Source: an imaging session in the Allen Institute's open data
# VIP cells in a sprinting mouse follow the pictures more than the running

VIP interneurons of the visual cortex are best known for becoming active when a mouse runs. This mouse put that reputation to an unplanned test. She gave up on her visual task after 13 minutes, and later settled into a cycle of hard sprints and dead stops while familiar pictures went on flashing beside her. Running raised the activity of about half her VIP cells, but modestly. The population responded far more when a picture failed to appear, and became six times as active when the pictures ended.

The cells also depended on which picture was in play. One picture more than doubled their response to a gap, and another let their activity climb with each repetition. Now and then most of them erupted together, often just after the eye had jumped to one side.

## The circuit and the experiment

VIP cells are inhibitory neurons named for the vasoactive intestinal peptide they make. Other work has shown that they inhibit somatostatin interneurons, which in turn inhibit the excitatory pyramidal cells. Active VIP cells can therefore loosen a brake on the local circuit. Somatostatin cells inhibit them in return, and the two types prefer opposite conditions: VIP cells favour weak contrast and are suppressed by strong contrast (Millman et al., 2020, eLife). Only VIP cells were recorded here, so everything said below about their partners is inference.

The session followed 36 VIP cells, 175 µm deep in layer 2/3 of primary visual cortex, in a female mouse six and a half months old. Their calcium signals were imaged 31 times a second with GCaMP6f. Activity is given either as ΔF/F, the percentage rise in fluorescence above rest, or as a rate of calcium events. Each event probably reflects several spikes, and both measures understate activity in dim cells. Unless stated otherwise, values are averages over all cells.

For an hour, one of eight natural pictures flashed for 250 ms every 750 ms, with grey in between. The picture repeated and then changed, and a lick after a change earned water. On 198 occasions a flash was left out, stretching the grey gap from 0.5 to 1.25 seconds. The mouse had seen these pictures in 53 earlier sessions, but omissions in only two. Five minutes of grey screen came before and after the task, and a repeated film clip closed the session.

In the first 13 minutes of the task she caught 28 of 48 changes. After that she caught 1 of 262. She showed no sign of drowsiness. In the last 27 minutes her pupil was 27% wider than when she was working, and she made 120 runs, typically lasting six seconds, peaking near 50 cm/s and separated by five seconds of rest. Most of this recording thus describes an aroused animal that is ignoring its task.

## The end of the pictures releases the population

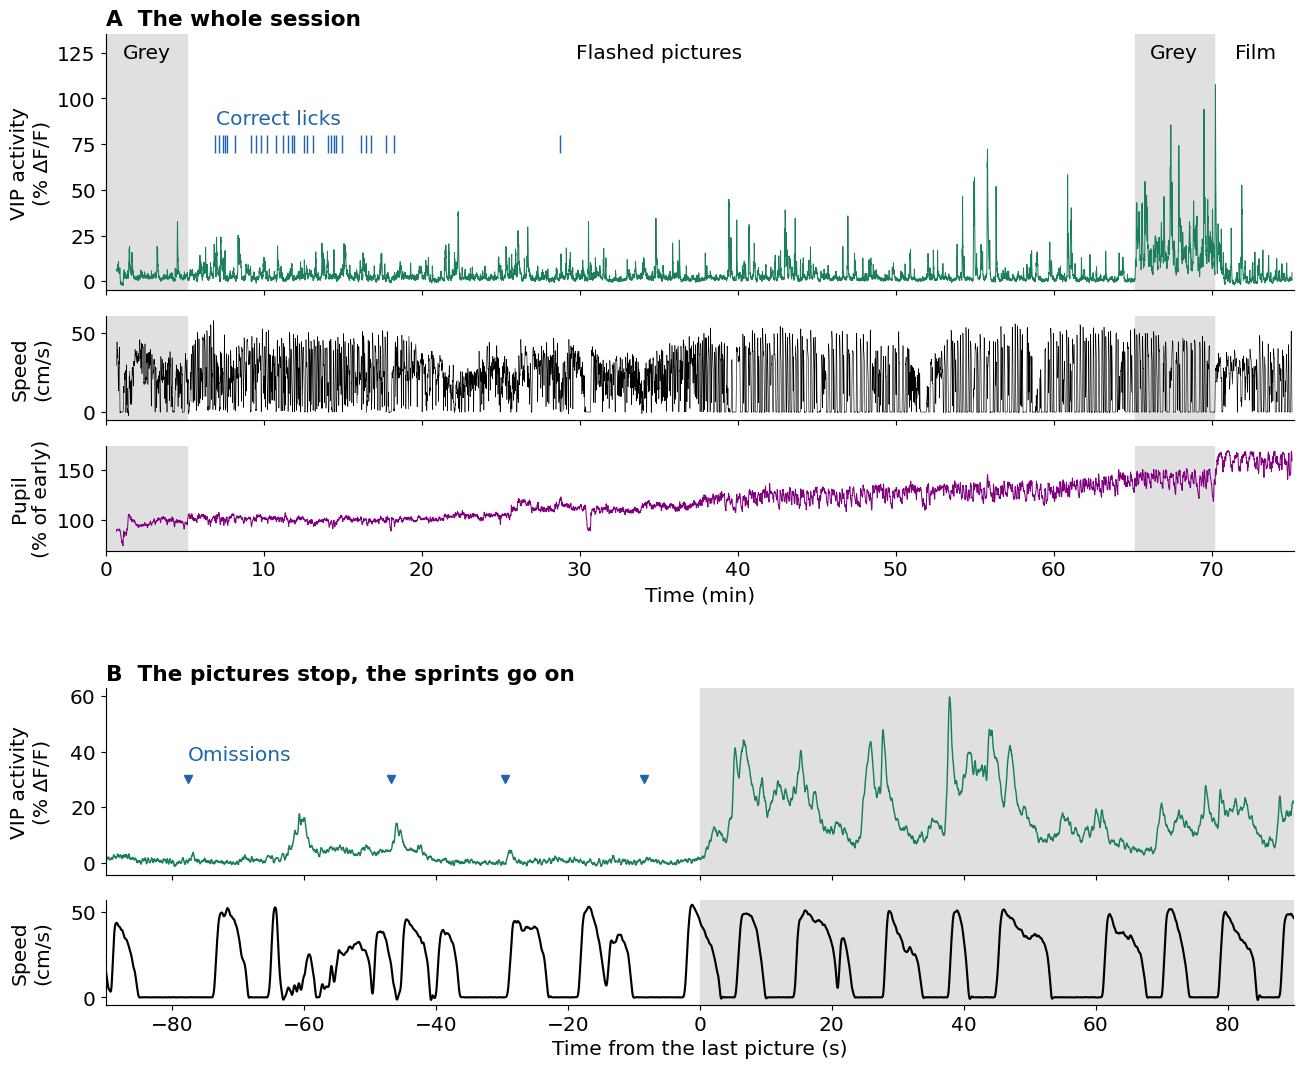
When the last picture went off, the cells came alive within seconds. Their rate rose from 2.3 events per cell per minute in the final five minutes of flashes to 14.1 on the grey screen. Mean fluorescence rose from 3% to 19%, and 35 of the 36 cells shared in the rise. It had not faded five minutes later.

Behaviour hardly changed across this boundary. Mean speed was 18 cm/s before and 17 after, and the pupil widened by only 4%. Counting only the moments when the mouse stood still, activity rose from 2% to 18%. The film first set off the largest burst of the session, five seconds in, but after half a minute the rate was back to 2.8 events per minute. The quietened cells were still seeing: 29 followed the film from one showing to the next, most of them weakly.

The simple reading is that patterned images hold VIP cells down, probably through somatostatin cells. But one result goes against that as a full account. The same grey screen before the task produced only 2.0 events per minute, no more than the pictures did (4.7 counting a surge in the first 40 seconds of recording, not plotted). Shifting focus does not explain the difference, because six cells whose resting brightness held steady averaged 4% on the first grey screen and 28% on the second. The cells may have grown more excitable over the hour while the pictures hid the change. The cause could be a rebound from prolonged stimulation or rising arousal, since the pupil was 46% wider on the second grey screen. This session cannot separate the two.

## A longer gap recruits more cells

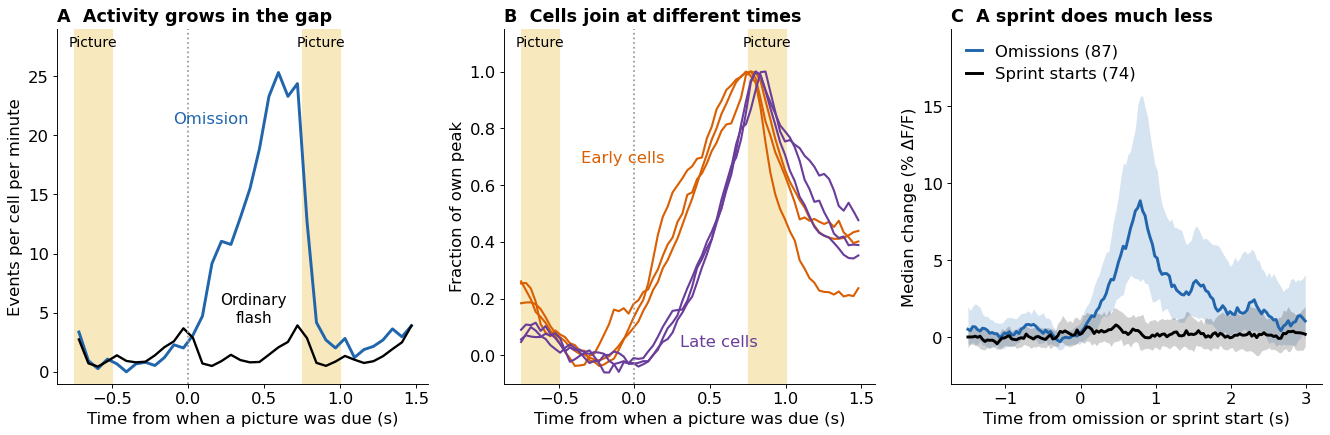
The same release appeared in miniature between flashes, as is known for familiar pictures (Garrett et al., 2020, eLife). The event rate fell to 0.5 per cell per minute shortly after a picture came on and climbed to 3.7 just before the next. When the picture was omitted, the climb continued to 24. The returning picture cut it to about 4 within roughly a tenth of a second.

Thirty of the 36 cells responded to omissions. The mean response, measured around its peak, was 6.8%. Two cells supplied 41% of the total, a share inflated by their brightness.

The cells did not all rise together. Fourteen already ramped up in the ordinary half-second gap. Three of the strongest of these reached a quarter of their omission peak 0.09 to 0.15 seconds after the picture was due. Three other strong responders showed almost no ramp in ordinary gaps and reached that point only at about 0.4 seconds. The order held in separate sets of trials, and other cells fell in between. It was not rigid: the early trio led in 59 of the 75 omissions in which both trios fired.

This pattern would arise if inhibition wore off after each picture and the cells crossed threshold one after another. No prediction of the missing picture is needed. Electrical recordings in the same task likewise found that visual cortical firing ramps straight through an omission (Nitzan and Buzsáki, 2025, Science Advances). The response here also did not wear out: an omission within about three seconds of another still gave 6.7%.

The events that mattered for the task lowered activity. No cell's immediate response distinguished the 315 picture changes from repeats, but the population dipped over the next two seconds, by 0.4 percentage points when the mouse did not lick. After rewards, as she stopped to drink, it fell by 2.4 points. The reward activation described in VIP cells across the cortex (Szadai et al., 2022, eLife) was not evident.

## Running lifts half the cells a little, and four track speed

In 74 sprints that began well clear of any omission, the mouse went from rest to about 42 cm/s and her pupil widened by 9%. The VIP population rose by a median of 0.4% (mean 1.2%). Omissions in the same part of the session gave a median of 6.7% (mean 8.7%). Across the task, running predicted about 1% of the variance in population activity in held-out data, or 5% with the largest peaks played down. Omissions predicted 9 to 10%, although in the median single cell each predicted only about 1%.

Running still mattered. Late in the task, average activity was 4.3% during running and 2.4% at rest, the event rate doubled from 1.5 to 3.2 per minute, and 18 cells were reliably more active. But close tracking of speed was confined to a few. On the final grey screen, four cells correlated with speed at 0.48 to 0.63, whereas the median cell correlated at 0.06. The cells' couplings to speed were much the same during the flashes as on grey (correlation across cells, 0.86), so the four might belong to a distinct VIP subtype. They supplied only a third of the rise with running during the flashes.

Running is known to enhance VIP responses to small stimuli while doing little for large ones (Dipoppa et al., 2018, Neuron), which could explain its weakness during the pictures. On the final grey screen, the start of a run did bring a surge of about 8 percentage points (20 runs), against 1 during the flashes. But the surge was mostly gone within a second or so, and overall the population averaged 20% when running and 18% at rest. One guess is that this mouse was so aroused that a five-second pause did not withdraw the neuromodulatory drive that usually accompanies running.

## The response to a gap depends on the picture before it

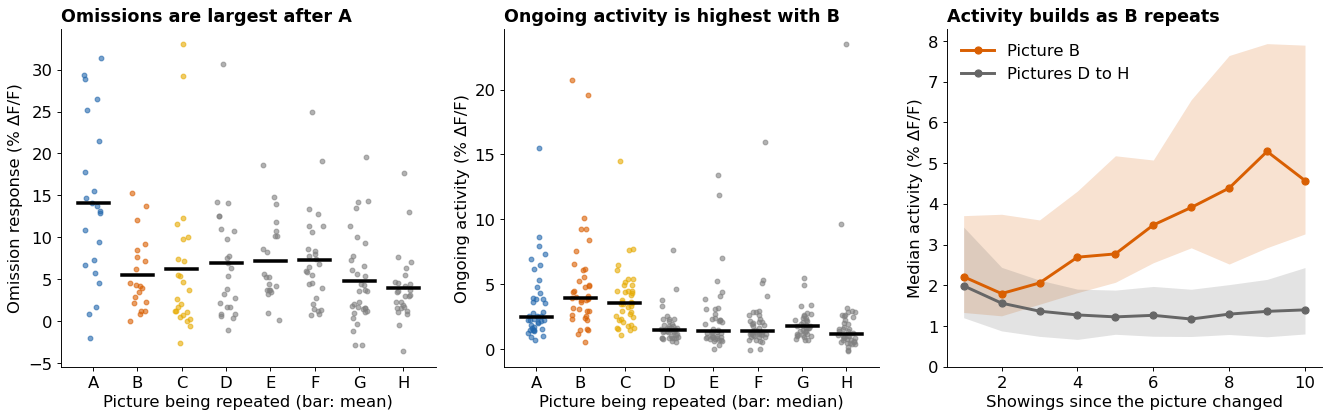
The screen is identical in every omission, yet the cells' response carried a trace of what had just been shown. After one picture, called A here, it averaged 14.1% over 22 omissions. After the other seven it averaged 5.9%. Thirty-four of the 36 cells responded more after A than after the rest, and for 27 it was the best of the eight.

Shuffling the picture labels produced so large a winner about once in 10,000 tries. The advantage appeared in both halves of the task, 10.6% against 4.6% and then 17.6% against 7.3%. It remained after allowing for speed, pupil size, eye position and time in the session.

Earlier analyses of this task concluded that VIP omission responses carry no information about which picture was omitted (Najafi et al., 2025, iScience). This field is a partial exception. The picture set the size of a shared response but left little of an identifying pattern. The cells together identified the picture on only 18% of held-out omissions, against 12% by chance.

The likely explanation is a local after-effect, since the ramp in ordinary gaps also doubled after A. Neighbouring cells view about the same patch of the screen, and whatever picture A contains there may leave an unusually strong rebound when it disappears. Because the picture just seen was also the picture expected, the recording cannot formally separate an after-effect from an expectation.

## One picture lets activity build as it repeats

Away from omissions, a different picture stood out. Median ongoing activity was 3.9% during sequences of picture B, 3.6% during C and 2.5% during A, against 1.4% for the other five. Twenty-eight cells distinguished among the pictures in this way, and 24 of them were most active with B or C. Their preferences were moderately stable. The median cell's profile over the eight pictures correlated at about 0.7 between the two half hours. Seventeen of the 28 kept the same favourite, where their shared bias alone would give about ten.

The effect of B took seconds to develop. Activity rose from 2.2% on its second and third showings to 4.9% on its seventh to ninth, and it did so in 23 of 30 sequences long enough to test. Speed and pupil size barely changed meanwhile. C gave a weaker, uncertain rise. The five quiet pictures, taken together, produced no such growth, and one of them produced a decline.

Slow accumulation of the calcium signal is an unlikely cause. The event rate rose too, and activity fell most of the way back within about two flashes once B was replaced. Repetition usually weakens cortical responses, so a plausible guess is that the inhibition recruited by B adapts and lets the VIP cells gradually escape. Since B gave only an ordinary omission response, the activity a picture permits and the rebound it leaves appear to be separate properties.

## Rare bursts follow omissions and sideways glances

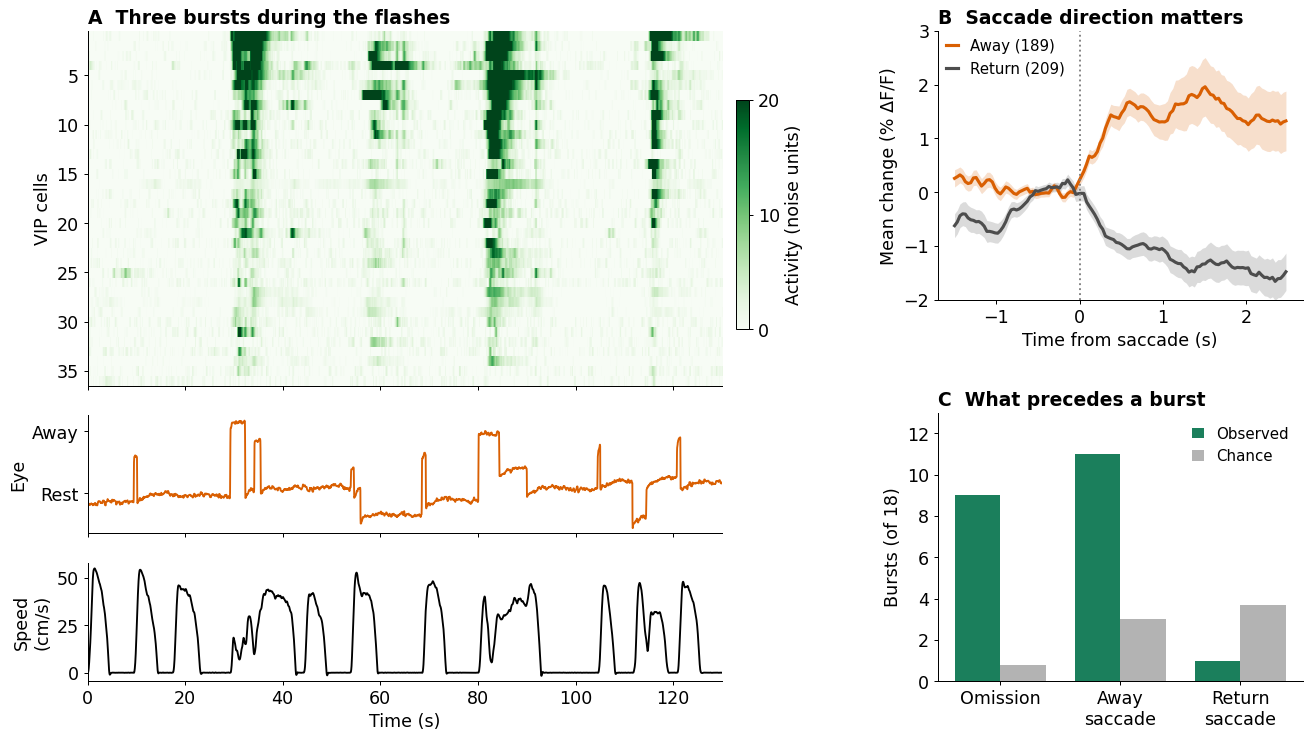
During the task these cells were mostly quiet. The median cell produced 0.9 events per minute, with a range from 0.07 to 17 that partly followed brightness. Four cells supplied 64% of the summed event amplitude. For 62% of the hour no cell stood clearly above its noise, and a typical omission drew detectable events from only three.

On 18 occasions, however, at least half the cells were active at once. With the cells' records shifted in time relative to one another, no more than ten ever coincided. The median burst lasted about a second and involved 23 cells, and the largest involved 32. Together the bursts filled 1% of the hour and held 27% of the summed event amplitude. The image moved no more than usual during them, and the surrounding tissue brightened only about a sixth as much as the cells.

Nine bursts began during an omission, where chance would give about one. The other frequent forerunner was an eye movement. This mouse often made a quick horizontal jump of the eye, a saccade, toward one particular side and then jumped back. Eleven bursts began within 2.5 seconds of a saccade in that "away" direction, against three expected by chance, or about six at moments with similar running. Only one followed a saccade in the return direction, and only three bursts had neither an omission nor an away saccade before them.

Ordinary saccades, clear of omissions, had a smaller effect with the same asymmetry. Away saccades raised activity by 1.4%, reliably so in 21 cells. Return saccades lowered it by 0.9%, reliably so in 18, largely undoing the preceding rise. Away saccades often came as a run began, but the rise was about the same, 1.3%, in the 46 that came without acceleration. They were far from sufficient for a burst: only 11 of all 241 were followed by one.

Saccade responses are known in about a fifth of upper-layer VIP cells (King et al., 2023, eNeuro), and visual cortex receives a direction-specific saccade signal from the pulvinar nucleus of the thalamus (Miura and Scanziani, 2022, Nature). A visual explanation is also possible, since moving the eye slides the cells' receptive fields onto another part of the picture. In its favour, the saccade effect was larger with pictures A to C (1.9 to 3.1%) than with the rest (0.1 to 1.2%), and bursts on the final grey screen bore no relation to saccades. Against it, 15 away saccades on the opening grey screen still raised activity by 1.6%. Both routes may contribute. Some large bursts also came as a run faltered, so an unmeasured startle or shift of posture remains a candidate.

## The omission response outlasts the mouse's interest

If the omission response depended on attending to the task, it should have faded when the mouse stopped working. Instead it grew, from 3.9% while she worked to 6.3% over the next 20 minutes and 8.7% in the last 27. Twelve cells increased reliably and one decreased. The strong responders largely stayed the strong ones, with a rank correlation of 0.80 between the two half hours.

Part of the growth may reflect her more frequent stops, because late omissions tended to give larger responses at rest than during running, 10.1% against 6.8%. With running omissions alone, the growth was from 4.4% to 6.8%.

Part is probably optical. The resting brightness of individual cells changed by factors of 0.25 to 2.5, as expected if the plane of focus drifted, and cells that brightened tended to gain most. The six cells with steady brightness nevertheless rose from 2.8% to 7.5%, and twelve that dimmed held their response. So the response certainly survived disengagement and probably strengthened, though the size of the gain is uncertain. The slow rise in excitability suggested by the final grey screen could be its cause.

## What this suggests about the circuit

In this one field of one mouse, the VIP population behaved like a group of excitable cells held in check by visual input. How far they escaped depended on the time since the last picture, which picture it was, how often it had repeated and where the eye had just moved. Running made a modest contribution, spread over about half the cells. These influences are far from the whole story: all the measured stimuli and behaviours together predicted only a fifth to a quarter of the variance in population activity.

If these cells disinhibit their neighbours as VIP cells do elsewhere, they would raise the sensitivity of this patch of cortex when its input falls away or grows stale, whether or not the animal is using that input. The rare bursts might come from mutual inhibition with somatostatin cells tipping briefly in the VIP cells' favour. That is a guess with a direct test: nearby somatostatin cells should fall silent during the bursts, and should weaken as picture B repeats.

